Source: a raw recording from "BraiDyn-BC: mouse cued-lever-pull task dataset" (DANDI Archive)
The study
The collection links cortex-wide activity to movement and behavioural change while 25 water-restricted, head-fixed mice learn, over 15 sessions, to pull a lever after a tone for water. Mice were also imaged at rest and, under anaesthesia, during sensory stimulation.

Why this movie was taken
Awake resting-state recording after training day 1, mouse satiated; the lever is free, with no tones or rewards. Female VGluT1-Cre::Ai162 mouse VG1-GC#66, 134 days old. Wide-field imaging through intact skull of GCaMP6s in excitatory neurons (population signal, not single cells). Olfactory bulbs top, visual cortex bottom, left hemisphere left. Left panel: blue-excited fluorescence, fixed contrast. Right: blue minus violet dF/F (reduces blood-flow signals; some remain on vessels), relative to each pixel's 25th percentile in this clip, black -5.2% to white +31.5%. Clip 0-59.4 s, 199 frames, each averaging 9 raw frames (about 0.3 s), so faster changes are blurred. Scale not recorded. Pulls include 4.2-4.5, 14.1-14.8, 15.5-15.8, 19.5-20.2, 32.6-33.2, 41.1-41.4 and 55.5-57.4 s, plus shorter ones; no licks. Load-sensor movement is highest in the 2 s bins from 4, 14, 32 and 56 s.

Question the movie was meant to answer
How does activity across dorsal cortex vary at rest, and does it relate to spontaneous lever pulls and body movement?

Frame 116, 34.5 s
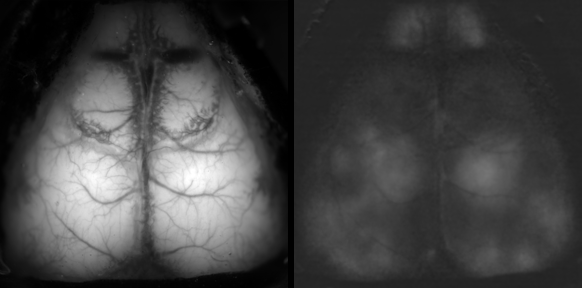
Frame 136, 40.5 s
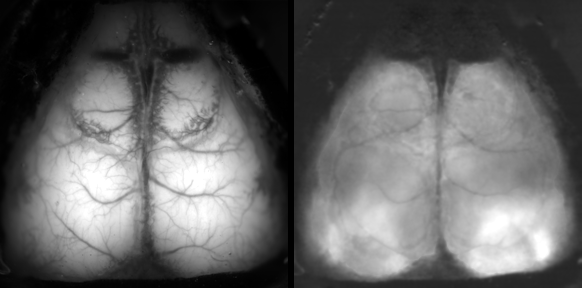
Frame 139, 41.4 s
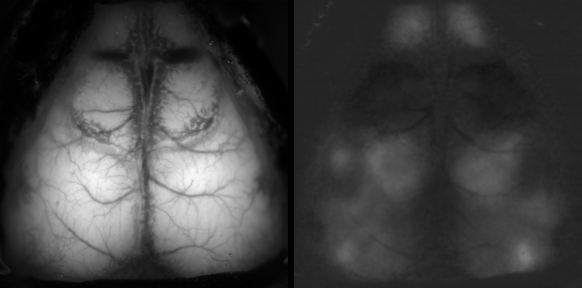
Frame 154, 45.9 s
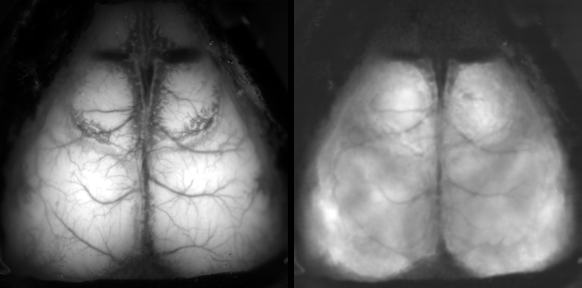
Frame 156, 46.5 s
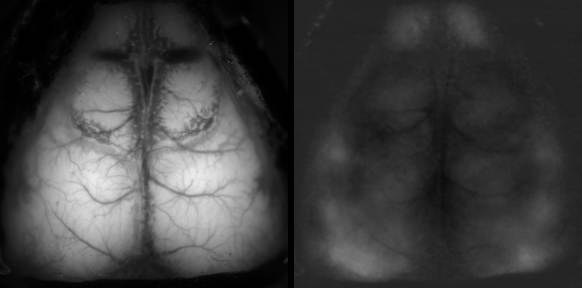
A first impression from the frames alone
A fixed, mainly left-sided lateral focus repeatedly outlasts bursts. Seen: a compact spot at apparently the same left lateral place stands out at 28.8, 41.4, 50.1 and 50.7 s, each after a cortex-wide burst. It stays raised at 50.7 s while nearly all other cortex is deeply low. Weaker signals near there appear at 27.0, 46.5, 47.4 and 49.2 s; the right counterpart is usually weak or absent. The notes mention the spot separately but not as one recurring site. Inference: it could be one whisker or lip representation driven by repeated contact of the right face with apparatus after each jerk, or a locally hyperexcitable site with after-discharge. A spot this small, on one side and persisting through the trough, is not explained by global decay.

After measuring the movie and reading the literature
One-sided touch-cortex spot outlasts some brain-wide bursts
In one minute of rest in one mouse, a small spot in the left, probably face or whisker, part of the cortex stayed active for up to about a second and a half after 5 of 11 cortex-wide bursts, usually without its mirror partner; ordinary facial sensation is the likeliest but untested cause.

The cause cannot be tested here: face video, atlas transform and this mouse's whisker map were not available. What follows separates what is seen from what is inferred.

Seen. A compact spot in left lateral cortex follows 5 of 11 cortex-wide bursts in one minute, in one mouse; in 4 of the 5 its mirror site stays near zero. Across five episodes its centre moves by less than one pixel SD. It exceeds its surround by 3-4 points of dF/F. Against burst times shifted around the clip, the left excess is larger than expected (mean 1.49 against 0.38, 0 of 194 shifts), with the caution that the site was chosen by eye.

Could processing have made it? Subtraction did not: the blue signal alone shows it and the inferred violet part is small. Motion did not. Averaging nine raw frames blurs fast events, so spikes and exact onset order are hidden, but it cannot create a fixed spot. The 25th-percentile baseline offsets a pixel without changing its fluctuations. The clip is a one-minute excerpt, so recurrence over the session is unknown.

Limits of the description. Six of 11 bursts give no strong spot, and one episode (27.0 s) has no burst before it. The 46 s episode is shifted and partly bilateral. In the deep trough the spot is barely above its own baseline, and mostly its surround is dark. A lagged model of the surround removes part of the excess, so slower local decay is a serious rival.

Inferred. Ten of 11 bursts coincide with lever pulls, far above the shifted average of 2.8, and spot contrast rises with body movement. Sensation from the right face around movement is therefore the simplest account. But only 2 of 7 spot onsets fall at a pull, movement in the previous two-second bin does not predict it, and an apparent link with the olfactory bulbs was not specific.

Other movies cut both ways. On day 4 a similar focus follows one of four bursts on the right, as normal touch cortex would allow. On day 14 the left site exceeds the right after two of three bursts, within broad activity, so a lasting left bias is not excluded. Both were task sessions. Other mice also show compact lateral foci.

The source paper reports one-sided whisker responses under anaesthesia, and left-right barrel coupling is known to fall during whisking. What is left as new is one clip's recurring, post-burst, one-sided focus: a modest lead, checkable with the day-1 face video.

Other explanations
1. Slower decay or less undershoot of a shared burst at this site, about 20%. For: from 49.8 s the spot's own signal only falls; a lagged-surround model cuts the excess at frames 97, 139, 168 and 170 from 3.2-3.9 to 1.6-2.8. Against: an excess remains; 6 of 11 bursts, including the large ones at 2.4 and 44.4 s, give no strong spot; 27.0 s has no preceding burst; global activity at lags explains 26% of contrast variance.

2. Locally hyperexcitable site with after-discharge, about 8%. For: fixed, left-biased here, and left above right in 2 of 3 bursts on day 14. Against: no compact left recurrence in 2 task movies; a right-sided focus on day 4; slow events rather than brief spikes, although 0.3 s averaging would blur any spikes. The source paper reports no aberrant short, large events.

3. Spontaneous, internally generated sensory-like motif, about 10%. Not separable without video. The published motifs I opened are described as bilateral.

4. Haemodynamic, vessel, motion or display artefact, about 2%. Signal agreement, sub-0.05 px shift at peaks, centroid SD below 1 px, no mark seen at the spot.

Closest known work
Nearest: PMC12307678 (opened, passages): right whisker-pad stimulation drives left barrel cortex, one-sidedly. Same: broad region and side. Differs: evoked, anaesthetised. Left as new: only the recurrence of a compact one-sided focus after movement-linked bursts at rest, in one clip.

PMC8253780 (opened, passages): barrel cortices of the two sides decorrelate during whisking. Same: one-sided activity is expected in active states. Differs: electrophysiology, no local focus.

PMC6510533 (opened, passages): ongoing wide-field activity is largely bilateral, less so far from the midline. Differs: no recurrent focus.

PMC7026117 (opened, passages): spontaneous sensory motifs in limb and barrel cortex. Differs: mainly isoflurane, voltage dye, described as bilateral.

PMC5604087 (opened, passages): epileptiform wide-field events in GCaMP6 lines. Differs: brief, broad, nearly always bilaterally symmetric.

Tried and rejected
Olfactory-bulb link (sniffing with whisking): raw r=0.37 beats all shifts, but after removing lagged global activity r=0.18, p=0.067, and the spot ranks only at the 69th percentile of cortical sites. Uniqueness: rejected; compact lateral foci occupy similar fractions of frames in all six movies (main spot 0.055, others up to 0.12), some one-sided. In the main movie itself the spot was the strongest lateral post-burst focus after about half of 9 bursts, with other sites winning the rest. Violet and motion artefacts: rejected. My earlier statement that day 14 was simply bilateral was too strong: frame-wise left-right r is 0.62, but left exceeds right after 2 of 3 bursts. Other mice were not atlas-aligned, so their sites match only by type.

